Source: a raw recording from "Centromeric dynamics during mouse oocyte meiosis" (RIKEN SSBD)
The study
Confocal time-lapses of mouse oocytes in meiosis, concerned with SUMO, PIAS ligases (which promote SUMO attachment), Sgo2 and PP2A at centromeres, and with centromeric cohesion.

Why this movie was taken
It is one of several recordings of oocytes expressing dominant-negative PIAS tethered to kinetochores through CENP-C. The linker is a Rec8 fragment, cleavable by its name here (Rec8f); a companion set uses a non-cleavable version (Rec8f(nc)) for comparison. It was not chosen for what it shows and may be uneventful. Left panel: fluorescence, a maximum projection of 10 planes 2.6 µm apart; green is mNeonGreen on the fusion, magenta is H2B-mCherry (chromosomes). Right panel: transmitted light, middle plane only. Field 30 µm, 0.119 µm per pixel; 161 frames about 5.86 min apart, 0 to 937.1 min. The stage at the first frame is not recorded, and no treatment time is given. Two frames are missing and black. Whole-field jumps are probably the microscope re-centring. Images are smoothed, gamma 0.8, with one fixed contrast per channel, so a weak channel may show mostly background; bleaching is uncorrected. Depth is lost in the projection.

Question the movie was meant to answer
How do the chromosomes and the green fusion signal behave over time in an oocyte carrying the cleavable tether?

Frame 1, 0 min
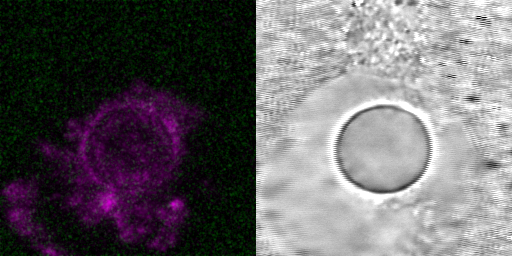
This oocyte is still in prophase I arrest, with its large nucleus, the germinal vesicle, intact. A smooth nuclear area lies against granular cytoplasm in transmitted light and holds a single round nucleolus about 11 µm across. H2B-mCherry shows uncondensed chromatin wrapped around that nucleolus and trailing into the nucleoplasm, with no separate bivalents yet. A perinucleolar rim like this is typical of fully grown, largely transcriptionally silent oocytes that are competent to resume meiosis. The brightest clumps are probably chromocentres, where pericentromeric heterochromatin clusters.

On resumption, the envelope normally breaks down, chromosomes condense into bivalents and a spindle aligns them. At anaphase I, separase cleaves Rec8 cohesin along the arms so homologues part, while Sgo2–PP2A keeps centromeric Rec8 dephosphorylated and uncut, holding sister chromatids together until meiosis II.

The experiment places dominant-negative PIAS at kinetochores through CENP-C, presumably to blunt local SUMO attachment. The construct's name puts mNeonGreen and PIAS on one side of the Rec8 linker and CENP-C on the other, so if separase cuts the linker, mNeonGreen should leave centromeres with the inhibitor around anaphase I. For now the fusion makes no clear centromeric foci. A faint signal in its channel fills the cytoplasm and is nearly half as strong over the nucleus, so some fusion may already exist but be kept outside, though autofluorescence could look the same.

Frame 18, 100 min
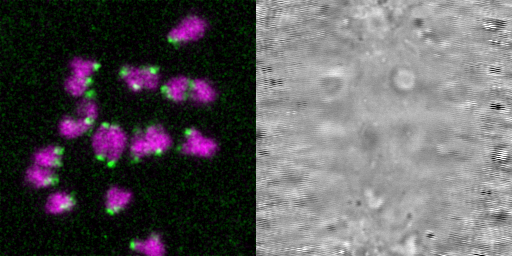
The oocyte has resumed meiosis and is now in early prometaphase I. The germinal vesicle still had its outline and a shrinking nucleolus at 12 min; by 18 min both were gone, so the envelope broke down between those times, as CDK1 activity rose. Chromatin was still thread-like then; by 35 min H2B-mCherry marked compact chromosomes, a few still looped, and by 47 min most were separate bodies.

The mNeonGreen fusion is first seen on chromatin as faint foci at 18 min and is bright at chromosome ends by 23–29 min, as expected for CENP-C on telocentric mouse chromosomes. Until 12 min its channel was weaker over the nucleus than over the cytoplasm, and that deficit vanished as the foci appeared. Existing protein therefore probably gained access to centromeres at envelope breakdown, although stronger binding under CDK1 could help.

The bivalents then spread apart, some nearing the field edge by 100 min. Many centromeres face inward and arms outward, resembling the prometaphase belt described in mouse oocytes, where chromosomes move along the surface of the microtubule mass (PMC12457643); microtubules are unlabelled here. At 76 min one bivalent is already drawn out to about 5 µm with a focus at each end, so some homologues are pulled apart early. No metaphase plate has formed. Persistent foci fit an uncut tether, as expected before separase activates.

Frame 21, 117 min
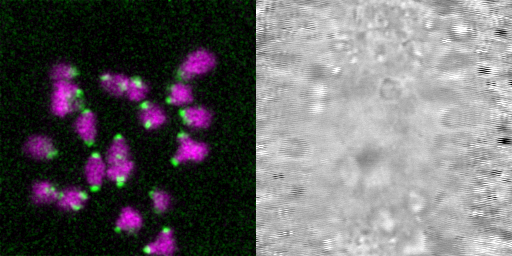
The oocyte is still in prometaphase I, but a few central bivalents are now being drawn out between their two homologous centromeres. At 100 min the bivalents in this region were rounded or overlapping. By 111 min one carried a mNeonGreen focus at each end, and by 117 min at least two are elongated along a similar axis, with end foci about 4 and 6 µm apart, though two overlapping bivalents could make up the longer one. Opposed pulling on the homologues probably causes this, as microtubules begin to organise into a bipolar array. Attachments this early are, in other mouse oocyte work, mostly lateral and unstable, so this is not proof of lasting biorientation. Rotation within the projection could also contribute.

Many outer bivalents keep both centromeres facing inward, some separated along roughly the same direction, which still fits a belt. The chromosomes exchange neighbours between frames and remain scattered over more than 20 µm, with no plate. The fusion stays at centromeres and homologues remain joined, so there is no sign of separase activity.

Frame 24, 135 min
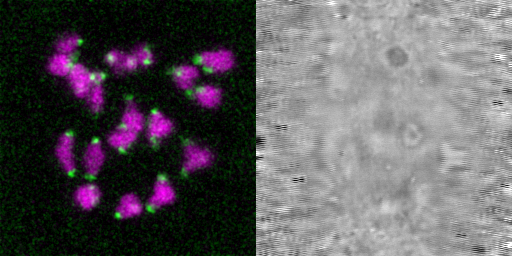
The oocyte remains in prometaphase I, but the pulling on bivalents is spreading beyond the centre and acting along a shared direction. By 135 min two neighbouring bivalents on one flank are drawn out side by side, each with mNeonGreen foci at both ends about 4.5 µm apart, and a central pair is oriented similarly. Several outer bivalents also separate their two centromeres roughly along this axis while their arms still point outward. Such parallel stretching makes chance rotation a weaker explanation and favours a probable bipolar microtubule array forming with its axis in that direction.

Attachments look unstable or incomplete: bivalents keep regrouping, several bunching at one edge, and others stay rounded. They still span about 22 µm, with no plate. Some foci dim at 129 min, but bright ones are back by 135 min, so coarse focal sampling is likelier than loss of the fusion. Homologues stay joined and the fusion stays centromeric, giving no sign of separase activity.

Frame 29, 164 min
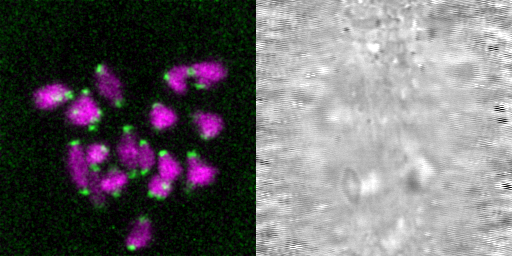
The oocyte is still in prometaphase I, but the bivalents are starting to congress. By 164 min roughly half lie in a loose band about 16 µm wide, crossing the axis along which homologues are pulled; at 135 min this region was sparse and ring-like. The band filled unevenly, mostly after 146 min, as nearby bivalents moved inward.

Tension also looks more sustained: one flank bivalent lengthened from about 4.7 to 6 µm between its mNeonGreen foci by 146 min and remains stretched. Others in the band, and one outside it, have centromeres at opposite ends along a similar axis. This strengthens the case for a bipolar microtubule array, with the band as its probable future equator.

Bivalents on the poleward side of the band, including some with both centromeres facing inward, and one isolated on the other side, probably lack balanced attachments. Overall spread remains about 22 µm. Homologues stay joined and the fusion centromeric, consistent with an uncut tether.

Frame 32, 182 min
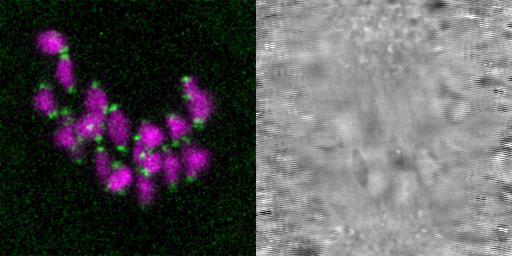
The oocyte is still in prometaphase I, and congression is advancing but uneven. The bivalent that lay isolated on the far side of the band had joined it by 176 min, while several on the opposite side moved inward. By 182 min most bivalents form a crescent, its arms curving towards one presumed pole around a chromosome-free centre. A growing half-spindle may occupy that space, leaving bivalents along its surface, as in the prometaphase belt, but microtubules are unlabelled and a tilted ring could project similarly.

Biorientation also looks more widespread: by 170 min many bivalents, including some outside the band, have mNeonGreen foci at opposite ends along the shared axis, and one central pair is about 5 µm apart at 182 min. The bivalent at one crescent tip still has its visible centromere signal on its inner side, so it probably lacks balanced attachment.

The overall span remains about 21 µm, with no compact plate. Foci look somewhat weaker from 176 min, within earlier focal variation; they stay centromeric and homologues remain joined, giving no sign of cleavage.

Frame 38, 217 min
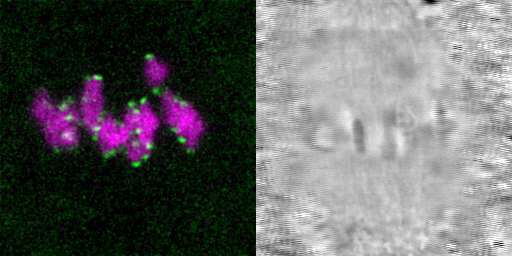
The oocyte is in late prometaphase I, and congression now brings most bivalents to a common equator, though not steadily. The crescent flattened mostly between 182 and 199 min, as bivalents on both arms moved inward and the chromosomes' extent along the pulling axis fell from about 20 to 12 µm. At 205 min two bivalents projected toward one presumed pole. One probably rejoined by 217 min; the other remains outside the band, yet its mNeonGreen foci lie at opposite ends about 4 µm apart. It may be bioriented but not yet balanced at the equator, as attachments are still being corrected.

Many band bivalents are also drawn out along this axis. Smooth, faintly striated cytoplasm flanks the band on both sides, with granules beyond, as expected if a bipolar spindle excludes organelles. Turning of the whole array could account for some flattening.

The band remains gapped and uneven, so this is not yet a tight metaphase plate. Homologues stay joined and the fusion stays centromeric, giving no sign of separase activity.

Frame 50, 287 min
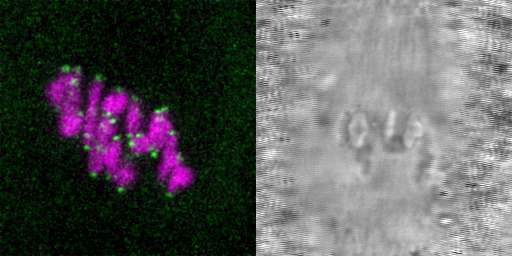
The oocyte is in late prometaphase I: most bivalents now look bioriented, but their alignment is best near 240 min and then begins to slip. The bivalent left outside the band moved back towards it by 228 min, and none stood apart at 240 min, which supports incomplete balance rather than failed attachment. The chromosomes then spanned about 10–11 µm along the pulling axis. Another bivalent projected poleward from one flank at 252–275 min; by 287 min it was no longer distinct from the flank group.

Many bivalents are narrow and parallel, with mNeonGreen foci at opposite ends, some about 6–7 µm apart, suggesting sustained pulling on still-linked homologues.

After 264 min the band became oblique, its flanks displaced towards opposite poles, so the span along the pulling axis reached about 15 µm by 287 min, while many bivalents and the faint cytoplasmic striations kept their axis. Simple in-plane turning of the spindle therefore fits poorly; uneven forces sliding bivalents along it are likelier, though tilting in depth could contribute. No compact plate has formed, so this is not yet metaphase I. The fusion remains centromeric and homologues joined, so separase has probably not yet acted.

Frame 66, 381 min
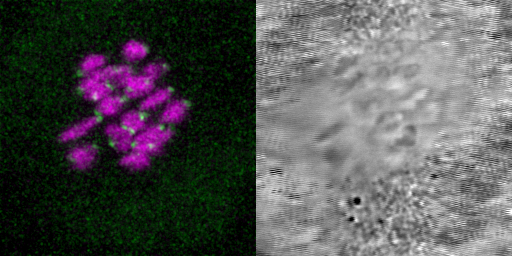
The spindle loses much of its earlier chromosome alignment and then turns. By 305 min several bivalents had slid poleward on both sides, widening their spread along the pulling axis from about 15 to 19 µm. Paired mNeonGreen foci still mark opposite ends of some bivalents, so pulling persists without stable equatorial balance. Attachment turnover or faulty error correction is possible; this oocyte alone cannot show that dominant-negative PIAS causes it.

The bivalents' common axis then tilted by roughly 50–60° overall, mostly after 351 min, with the smooth, organelle-poor cytoplasm reorienting alongside. This fits whole-spindle rotation, though the oocyte may have rolled.

At 381 min two chromosomes remain outlying near one presumed pole. One is rod-shaped with an obvious focus only at its inner end, but what is probably the same rod carries foci at both ends at 351 min, so it is more likely a stretched bivalent off the equator than a separated homologue. There are no two segregating sets, so anaphase I is not evident.

The centromeric fusion weakens gradually, its brightest foci losing about a quarter of their intensity after 287 min, with no abrupt step. Oocytes with the non-cleavable tether also dim before anaphase, so bleaching or turnover is likelier than early cleavage.

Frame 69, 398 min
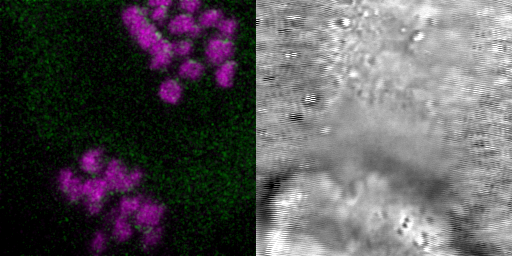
The oocyte has entered anaphase I and separated its homologues into two sets. Bivalents were still drawn out at 387 min. By 392 min they had loosened into smaller, more numerous bodies spread about 21 µm along the spindle axis, and by 398 min the sets' visible centres lay about 20 µm apart, across a chromosome-free gap. Separase has therefore probably cut arm cohesin between 387 and 392 min, with rapid poleward movement and spindle elongation following. No compact plate preceded this; meiosis I in mouse oocytes is known to proceed despite a rare misaligned bivalent (PMC3898714).

Centromeric mNeonGreen weakens from 392 min, and by 398 min its brightest foci have about half their intensity just before anaphase. This is what cleavage of the Rec8 linker and release of the fusion would produce, but four oocytes carrying the non-cleavable linker dim to roughly 55–70% at the same stage. The drop alone is therefore not evidence of cleavage: chromosomes moving between widely spaced planes probably cause much of it, as H2B-mCherry dims too.

The lower set lies within a bulge bounded by a dark curved edge, probably the cortex beginning to form the first polar body. Overlap and cropping prevent judging equal segregation.

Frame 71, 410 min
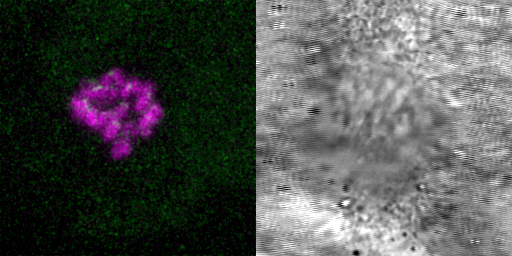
The oocyte is in late anaphase I to telophase I, and the set of chromosomes that stays in view, probably the one kept by the egg, is gathering into a ring. Its chromosomes, still distinct at 398 min, close up from about 13 to 11 µm across and partly merge in H2B-mCherry. This fits microtubules focusing at the pole and chromosomes packing together. The trailing chromosome draws nearer but still protrudes on the midzone side. At 404 min the partner set shows only at the field's edge, at least 23 µm away, so separation continued even allowing for re-centring. By 410 min it is out of view, so polar-body extrusion cannot be confirmed.

Centromeric mNeonGreen foci are somewhat clearer on several chromosomes at 404 min, then mostly faint at 410 min, so focal position still affects how they look. Their persistence shows that not all of the fusion has left centromeres, at a stage when separase has already parted the homologues. Uncut linker could remain, perhaps shielded by centromeric Sgo2–PP2A, or intact fusion could be binding again; both are guesses.

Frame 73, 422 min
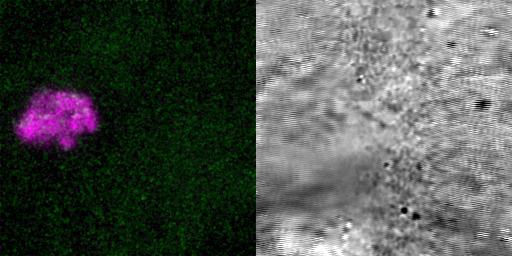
The oocyte is in telophase I, and the chromosome set it probably keeps is packing into one compact mass. At 410 min the ring still had two chromosome-poor openings; they shrink by 416 min and are barely visible at 422 min, while the set shortens along the segregation axis from about 11 to 7–8 µm but narrows across it only from 11 to 10 µm. Microtubules focusing at the pole and chromosome-to-chromosome adhesion could draw it together, although a ring tipping towards edge-on would look similar. The trailing chromosome has nearly joined the mass, so it is probably late rather than lost. H2B-mCherry gives no sign of an expanding nucleus; mouse oocytes normally go to meiosis II without re-forming one.

Weak mNeonGreen persists as small patches, several on the poleward side at 416 min, where leading centromeres would lie. Some fusion is therefore still bound, and sister cohesion cannot be judged in this crowded mass.

The chromosomes and smooth spindle region shift about 7 µm together, mostly by 416 min; cell movement or re-centring could explain this. Polar-body extrusion remains unconfirmed.

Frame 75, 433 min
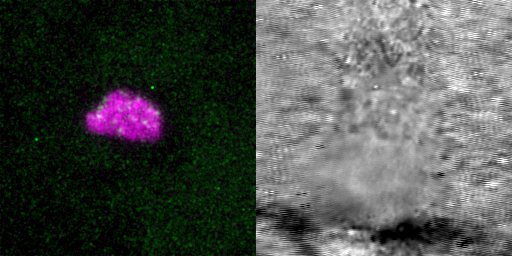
The chromosome set probably kept by the egg has finished packing, and the oocyte is in late telophase I. The trailing chromosome, still protruding at 422 min, has joined the mass by 428 min, supporting the view that it was late rather than lost. The set shortens along the segregation axis from about 8 to 6 µm by then and changes little by 433 min. It is domed on the poleward side and nearly flat towards the midzone, as expected if chromosomes converge on one spindle pole, and H2B-mCherry still shows no re-forming nucleus.

Weak mNeonGreen foci are somewhat clearer, several along the poleward rim, where leading centromeres would lie. Some fusion is therefore retained, though its sisters cannot be resolved.

Smooth cytoplasm, probably the spindle midzone, extends about 10 µm from the chromosomes to a dark edge that may be the cortex near the polar body. Chromosomes and spindle region moved about 8 µm sideways together, so cell movement or re-centring is likely. The partner set is out of view, leaving extrusion unconfirmed.

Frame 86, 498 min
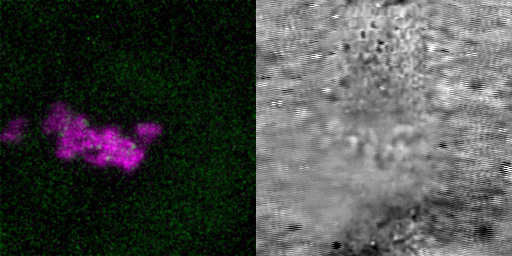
The oocyte has probably moved from telophase I into prometaphase II: its retained chromosome set unpacks and spreads instead of forming a nucleus. The mass widens slowly, from about 9 to 12 µm by 474 min. It then loosens quickly, with small bodies protruding or detached at both ends by 486 min and about 19 µm spanned by 498 min. Turning could explain part of the early widening, but not the separated bodies.

mNeonGreen foci, previously clearest on the poleward rim, lie on both faces by 469–474 min. Centromeres have probably lost their anaphase orientation and are being pulled anew as CDK1 activity rises and a meiosis II spindle assembles. The smooth midzone region also loses its clear outline.

The two outliers could be misaligned sister pairs or prematurely separated chromatids, expected if centromeric cohesion were weakened; their foci cannot decide this. The foci brighten while the chromosomes are packed, peaking near 469 min close to their level just before anaphase, and halve as the mass spreads. Oocytes with the non-cleavable tether do the same, so crowding and focus probably explain much of this, and a substantial part of the fusion may never have left.

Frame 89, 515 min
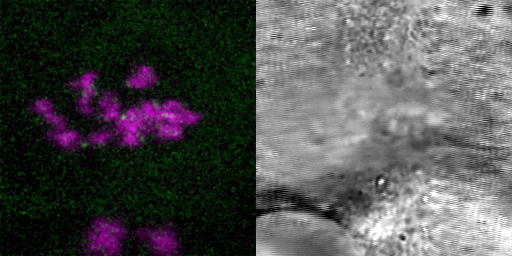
The egg's chromosomes are still in prometaphase II, and their cohesive mass is now breaking up. Loosening is gradual until 510 min, when gaps open on one side; by 515 min that half has become several separate bodies while the other remains clumped. Adhesion between chromosomes has probably weakened as uneven microtubule pulling begins, though turning of the array could expose some gaps. The outlier at one end stretches to about 4 µm and moves off the band by 510 min; the other leaves view after 504 min or rejoins.

A few mNeonGreen foci remain, but many separated bodies show none clearly and consistent pairs are lacking. Whether these are intact sister pairs or prematurely separated chromatids is therefore unresolved.

Two chromatin clumps, each about 4–5 µm, come into view about 14 µm away, in granular cytoplasm beside a dark curved boundary. They are probably the partner set in the first polar body, supporting extrusion, although a complete dividing membrane is not visible.

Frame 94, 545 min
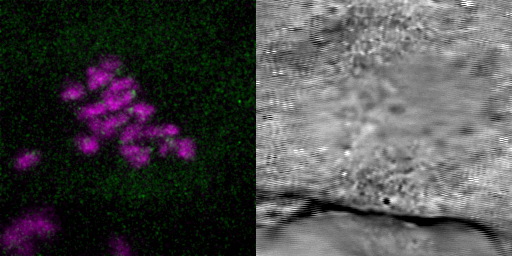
The egg is in prometaphase II and its chromosomes are probably becoming bioriented on a new spindle. The half still clumped at 515 min opens by 527 min, supporting real loss of adhesion rather than turning alone. By 539–545 min many bodies are short, parallel rods within an oblique band, and their spread along the shared rod axis falls from about 20 to 15 µm. This fits congression, although rotation could contribute. The axis runs roughly along the cortex, as expected of a mouse meiosis II spindle, with smooth, organelle-poor cytoplasm beside the band.

Opposed pulling into rods would require linked sisters, so many pairs may still be cohesive. mNeonGreen foci persist but are too sparse and faint to establish this. One chromosome body remains about 7 µm off the band, perhaps the earlier outlier, and could be a misaligned pair or a lone chromatid.

A dark boundary, continuous by 539–545 min, now separates the egg from most of the partner chromatin, strengthening the case for first polar body extrusion.

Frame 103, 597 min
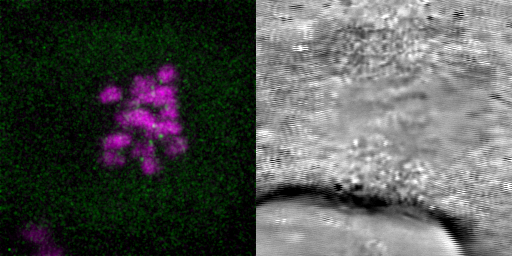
The egg is in late prometaphase II, and congression resumes after a setback. At 551 min the band opens into scattered bodies spanning about 18 µm along the presumed spindle axis, so the narrowing by 545 min was not stable alignment; some turning of the cell may add to this. Bodies on both sides then approach the centre. Two on one side join by 574 min, while the one left on the opposite side follows more slowly, almost reaching the group by 597 min. The chromosomes then span about 10 µm along the axis and 13 µm across it.

Movement inward from both sides suggests that most are attached to both poles, which requires linked sisters. A few mNeonGreen foci lie roughly along the middle of the band, where sister centromeres normally sit at meiosis II, but they are too sparse to prove cohesion. No compact plate has formed.

Smooth cytoplasm extends on both sides of the band, parallel to the cortex. The partner chromatin lies beyond the dark boundary, so the first polar body has very probably been extruded. It overlaps a smooth, rounded area with much less mNeonGreen-channel signal than the egg's cytoplasm, which may be the polar body itself or fluid in the perivitelline space around it.

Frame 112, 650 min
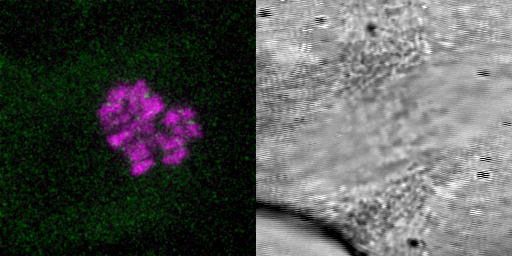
The egg is still in prometaphase II: its chromosomes hold a loose equatorial cluster but fail to settle into a metaphase II plate. The straggler left on one side at 597 min joins the group by 609 min, completing that congression. Little net alignment follows. Several bodies are parallel rods at 621 min, when one stretches out towards a presumed pole, and a fainter body projects on the same side at 644 min. By 650 min a narrow cleft splits the cluster, still roughly 11–12 µm in each direction. Continuing attachment turnover probably explains this, although tilt of a ring could open the cleft. No widening gap suggests anaphase II.

The smooth spindle region slants by 650 min, no longer parallel to the nearby cortex, while the polar body boundary shifts away. The spindle may be turning, or the egg rolling.

Sparse, faint mNeonGreen foci remain, without consistent pairs, so sister cohesion is still unresolved; unstable alignment would fit weakened cohesion but does not show it.

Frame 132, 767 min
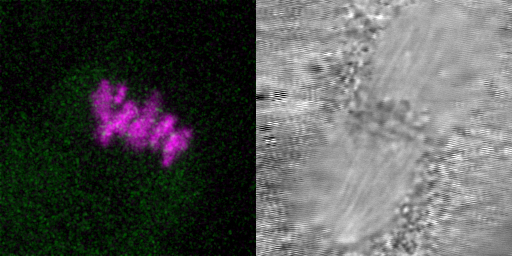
The egg has finally brought its chromosomes to a loose metaphase II plate, so the failure to settle noted at 650 min was a delay. The cleft closes by 668 min, and by 709 min many chromosomes lie as parallel rods along a shared axis. Those protruding poleward are then drawn in, mostly between 709 and 750 min, narrowing the set along that axis from about 11 to 7 µm while it stays about 13 µm across. The plate is not steady: rods protrude again from 756 min and it measures 8–9 µm with uneven edges at 767 min.

Striated, organelle-poor cytoplasm now flanks the band on both sides, as expected of a bipolar spindle seen side-on. Rods and striations turn together by roughly 30°, so the spindle or whole egg rotates; a ring tipping edge-on may explain part of the narrowing.

Sustained alignment suggests that most sisters remain linked and bioriented, though lone chromatids could hide in the plate. mNeonGreen foci stay sparse and faint without a clear further decline, so nothing suggests a second wave of release. No anaphase II is visible; unfertilised mouse eggs normally arrest at metaphase II.

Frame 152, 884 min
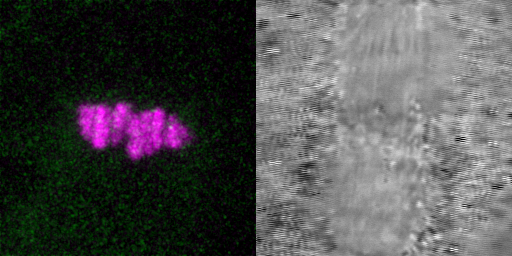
The egg is holding a metaphase II plate, as expected of an unfertilised egg kept arrested by Emi2 restraining the APC/C (PMC11811201). H2B-mCherry shows a band about 12–14 µm across throughout, and no chromosome set separates over almost two hours.

The plate remains dynamic. It loosens at 826 min, when one body projects about 2–3 µm poleward, and another projects on the opposite side at 843 min. It opens furthest at 850–855 min, when several rods protrude on both sides and the set spans about 9 µm along the spindle axis. It closes again to 7 µm by 867 min. By 884 min none stands apart, and most chromosomes are parallel rods about 5 µm long, although one side still steps poleward. Small imbalances in microtubule pulling, still being corrected, probably explain this; the quick return from both sides suggests that these rods are attached to both poles.

The smooth, striated spindle region swings upright by 808 min, tilts back at 826 min, then settles upright by 867 min, so the spindle or whole egg rocks rather than turning steadily.

Faint mNeonGreen foci come and go within the band without a trend, so some fusion remains and focus affects which are seen. Rods held at the equator favour linked sisters, but consistent centromere pairs are lacking, so lone chromatids cannot be excluded.

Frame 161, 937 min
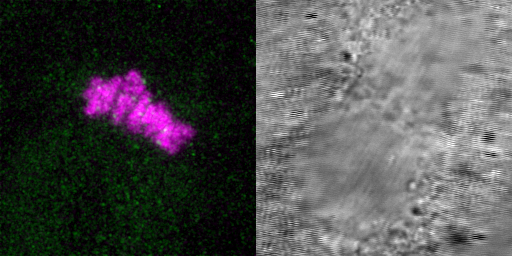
The egg is still holding metaphase II when the recording ends, consistent with Emi2-dependent arrest, and its plate loosens and recovers once more. Gaps open between chromosomes at 902 min, and at 908 min a fainter body stands off the plate by about 3 µm towards one presumed pole. It is already moving back at 914 min, mostly drawn in by 920 min and no longer distinct at 925 min. This return suggests force from both poles, so it is more likely a linked sister pair than a lone chromatid, though its centromeres cannot be read.

Plate and spindle striations swing together by roughly 30°, mainly between 902 and 920 min, then stay tilted, so the spindle or whole egg has turned. At 937 min the band is about 14 µm across and 5 µm thick, with no anaphase II.

A few faint mNeonGreen foci persist in the plate. Across the movie, the centromeric fusion fades by roughly a third before anaphase I, dips further as homologues part, brightens while the chromosomes are packed and is weak throughout meiosis II. Linker cleavage could contribute to the later loss, but four oocytes with the non-cleavable tether follow much the same course, so this movie does not demonstrate release.

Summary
The oocyte leaves prophase I arrest, segregates homologues and probably reaches metaphase II arrest. Chromatin surrounds an intact nucleolus at 0 min. The germinal vesicle breaks down between 12 and 18 min; the CENP-C fusion then marks centromeres, faintly at 18 min and brightly by 23–29 min, and chromosomes are compact by 35 min. Bivalents first spread out, then microtubules, inferred rather than seen, stretch and gather them at an uneven equator, best aligned near 240 min. Alignment slips by 287 min and more from 305 min, and the spindle turns. Homologues part between 387 and 398 min, when separase has probably cut arm cohesin, without a compact plate beforehand.

The egg's set packs into a mass by 433 min and no nucleus re-forms. It loosens by 498 min as prometaphase II begins. Partner chromatin beyond a dark boundary makes first polar body extrusion very probable by 597 min. Congression falters repeatedly, but a loose metaphase II plate forms by about 750 min and persists, opening briefly at 855 and 908 min, to 937 min, consistent with Emi2-dependent arrest. Sustained alignment favours linked sisters in most pairs.

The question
The movie answers this partly. Chromosome behaviour is clear: homologues separate at 392–398 min, and the egg's chromosomes realign by 750–767 min. The fusion is bright at centromeres from 23–29 min and fades by roughly a third before anaphase I. Its brightest foci halve by 398 min, recover to nearly their pre-anaphase level while chromosomes are packed (469 min), and are weak from 498 to 937 min. By its name the construct would lose mNeonGreen on cleavage, so partial release remains possible. However, four oocytes with the non-cleavable tether show a similar fading, a similar dip at anaphase I and similarly weak foci in meiosis II, each compared with its own earlier level. The time course here is therefore not evidence of cleavage; bleaching, focus, coarse planes and crowding can explain much of it. Cytoplasmic mNeonGreen rises gradually before anaphase, so it does not report released fragment either. Loss of sister cohesion is neither shown nor excluded.

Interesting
1. Bivalents lose alignment from about 264 min, yet anaphase I follows by 398 min. Kinetochore attachments may be poorly corrected while the checkpoint tolerates this. Several oocytes in both tether sets also divide without a compact plate, so cutting the tether is not needed for it; whether dominant-negative PIAS is the cause is open. Compare controls expressing a tether without PIAS, imaging Mad2 and cold-stable microtubules.

2. Prometaphase II is unstable: chromosomes become outliers at 498 and 545 min, scatter at 551 min and reach a loose plate only by about 750 min. Weakened sister cohesion or slow spindle assembly could explain this. The instability is clear, and outlying bodies also appear at meiosis II in at least two non-cleavable oocytes, but its abnormality is uncertain without controls lacking PIAS. Chromosome spreads with centromere and Rec8 staining, plus labelled microtubules, would separate these explanations.

3. The fusion reaches centromeres within about 6–12 min of envelope breakdown, just as its weaker signal over the nucleus disappears. Cytoplasmic protein probably gains access at breakdown, though CDK1 may also strengthen CENP-C binding and autofluorescence could mimic the nuclear deficit. The timing is well supported; the mechanism is probable. Blocking translation before resumption, photobleaching the cytoplasm, or CDK1 inhibition after envelope breakdown would test it.

